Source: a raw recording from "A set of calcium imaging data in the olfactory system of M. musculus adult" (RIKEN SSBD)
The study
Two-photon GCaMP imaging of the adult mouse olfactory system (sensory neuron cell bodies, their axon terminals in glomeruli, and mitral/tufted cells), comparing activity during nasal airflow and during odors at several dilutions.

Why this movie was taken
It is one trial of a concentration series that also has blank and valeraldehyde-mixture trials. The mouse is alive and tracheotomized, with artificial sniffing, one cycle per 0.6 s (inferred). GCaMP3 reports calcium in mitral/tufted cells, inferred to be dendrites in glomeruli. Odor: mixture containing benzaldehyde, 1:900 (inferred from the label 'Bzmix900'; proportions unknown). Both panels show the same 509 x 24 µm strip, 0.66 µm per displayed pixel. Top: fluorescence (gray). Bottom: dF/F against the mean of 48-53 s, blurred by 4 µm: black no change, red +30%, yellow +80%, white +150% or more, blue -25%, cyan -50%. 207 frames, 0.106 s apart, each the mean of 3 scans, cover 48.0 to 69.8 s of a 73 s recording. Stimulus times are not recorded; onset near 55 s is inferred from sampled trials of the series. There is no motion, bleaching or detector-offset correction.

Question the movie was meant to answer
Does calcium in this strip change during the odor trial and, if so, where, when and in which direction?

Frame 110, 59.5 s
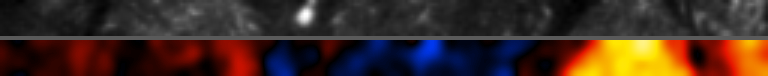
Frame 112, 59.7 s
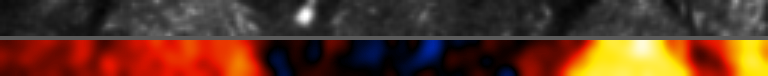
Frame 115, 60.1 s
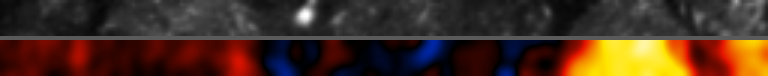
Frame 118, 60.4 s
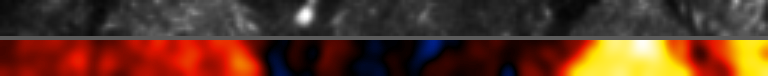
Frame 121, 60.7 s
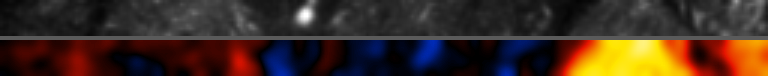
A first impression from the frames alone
The first glomerulus changes its place in the sniff cycle and then returns. Frames, as measured in the notes: the first glomerulus lags the central patch slightly before the response, leads by about 0.1 s during 57-61.7 s, then falls back into step by 64-65 s although it is still strongly active. Shared movement cannot easily reverse the order, and calcium level alone does not set it. Inference: odor-driven and airflow-driven input may reach these tufts at different phases, so phase could reveal which input dominates. If so, the second phase may be a stronger version of the airflow-timed drive, perhaps odor-primed.

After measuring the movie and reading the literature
Odor shifts a glomerulus earlier in the sniff
In all four odor recordings examined from one mouse, one olfactory-bulb glomerulus brightened 49 to 277 thousandths of a second earlier in each sniff during odor than before it (20 in the single no-odor trial), and in two of them it slid back to within 30 of its old timing while still strongly active.

What cannot be tested comes first. The files carry no airflow, valve or odor trace, each condition was seen once in one mouse, and only one blank could be opened. Cause and mechanism are therefore open.

What is seen: in air, this strip of olfactory bulb brightens once per 0.6 s artificial sniff. In the main movie the first glomerulus peaks 32-41 ms after the central patch, then leads by 92-107 ms over 57-61.8 s of the odor response, then slides back to +1 ms by 64-65.8 s and +27 ms at the end. On a fixed clock the central patch moves 21 ms and the glomerulus 114 ms. The reversal is real.

Processing did not make it. Averaging three scans shifts the lag by at most 0.6 ms, no glomerular pixel is clipped, gamma is irrelevant, and placebo shifts inside the pre-odor period are at most 17 ms. A fixed-phase rhythm on the real slow response shows no reversal.

The advance occurs in this glomerulus in 4 of 4 odor trials (-134, -49, -277, -75 ms), against -20 ms in the one blank. Four regions advance in 16 of 16 odor region-trials, though the two smallest (-35, -37) overlap the blank's largest (-38). Calcium level alone does not set it: at overlapping levels timing is -87 versus +11 ms in the main movie and -29 versus +57 in Val900, during versus after odor.

The return in a still-active glomerulus is narrower: 2 of 4 trials. After the strongest odor it stays 78 ms early; after the weakest, activity is gone. Even the two positive cases miss the old timing by 26-30 ms in opposite directions, and the blank drifts 32 ms by itself. Pre-odor timing differs by 65 ms between trials, so cross-trial comparison fails.

The first reader's idea that odor-time and air-time activity occupy different places in the sniff is thus supported for timing, not for cause. Earlier input and earlier cut-off both fit; the advance grows as responses decline in two trials, which hints at cut-off, though published adaptation delays responses. An odor-primed airflow drive is compatible with two trials, but gradual return and the strongest-odor trial favor slow clearance, an acknowledged source of post-odor transients. 'Tufted' and 'mechanosensory' are untested.

Odor-evoked phase advance in mitral cells is established (PMC7378796). The probable source, Iwata et al. 2017, could not be opened. What remains as possibly new is the partial return of air timing under sustained activity, not found in what I read. Recorded airflow, an odor-clearance trace, repeated blanks, and stopping airflow in the late phase would decide it.

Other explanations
1. Shared movement: 0.03. Regions move by different amounts; cyclic x displacement of the bright cell in the main movie is 0.13, 0.03, 0.16 px before/during/after. In the blank and Val8100 it was larger during than before, so 'smaller in odor' holds in 3 of 4 odor trials only.
2. Processing (averaging of 3 scans, gamma, clipping, envelope, detrending): 0.02. Averaging error at most 0.6 ms; fixed-phase null bias at most about 9 ms over all movies. dF/F panel and its blur not used.
3. Indicator saturation or calcium level as sole cause: 0.05; opposite timing at overlapping levels. Waveform distortion may contribute.
4. Airflow change at the odor valve as main cause: 0.1. The blank gives -20 ms (n=1), and C and left barely move. Not excluded, since no airflow trace exists.
5. Reference movement: about 20 of 114-134 ms in the main movie.
6. Truncation of each response by adaptation, depolarization block or inhibition rather than earlier input: about 0.4. The advance grows as the response declines in Bz900 and Val900, and Val100 becomes near antiphase as it sinks. Against a simple form: PMC4672005 reports that adaptation delays excitatory responses.
7. Late phase = slow odor clearance or off-response rather than primed airflow drive: about 0.6, against about 0.2 for priming. Val100 staying early and the gradual return favor clearance; near-baseline timing in Bz900 and Val900 does not.

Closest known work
Nearest opened: PMC7378796 (passages). Bulb input and output lock to the sniff in air; it states that mitral cells use phase advance during excitation (citing Fukunaga 2012, Igarashi 2012) and has a section on odor-evoked phase shift in putative mitral cells. Same: odor advances phase. Different: single cells and electrophysiology. Left as new: a return toward air timing in a glomerulus still strongly active (2 of 4 trials).
PMC4672005 (opened): higher concentration gives earlier responses; adaptation delays them. Different: awake, shifts of milliseconds, adaptation opposite to the trend here.
PMC12236928 (passages): larger glomerular responses start earlier; onset latency, not cycle phase.
PMC6597857 (passages): artificial inhalation imaging; small post-odor transients attributed to incomplete clearance, favoring rival 7.
PMC3027679 (passages): airflow drives sniff-locked mitral/tufted activity, flow rate changes patterns.
PMC3610170 (passages): apparent offset responses can come from sniffing changes; awake mice, less relevant under a fixed sniff clock.
Iwata et al. 2017: not opened.

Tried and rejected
Artefact tests that found nothing: detrending order, second reference, thirds and rows of G1, fixed-phase null, placebo windows, three-scan averaging simulation, gamma, clipping. Bright cell as phase reference: amplitude 0.01-0.03 in most windows, too weak. Dose rule: fails, Val8100 (-75) exceeds Val900 (-49). Val8100 transition window 61.6-63.4 s: 25-90 ms depending on detrending, not used. Absolute phase across trials: rejected, pre-odor G1-C timing ranges 27-92 ms, as wide as the smaller shifts, so the first reader's spread criterion is met for Val900 and Val8100 if trials are compared; only within-trial shifts are used. Pre-odor two-cycle scatter is large in blank (30 ms) and Val8100 (27 ms).

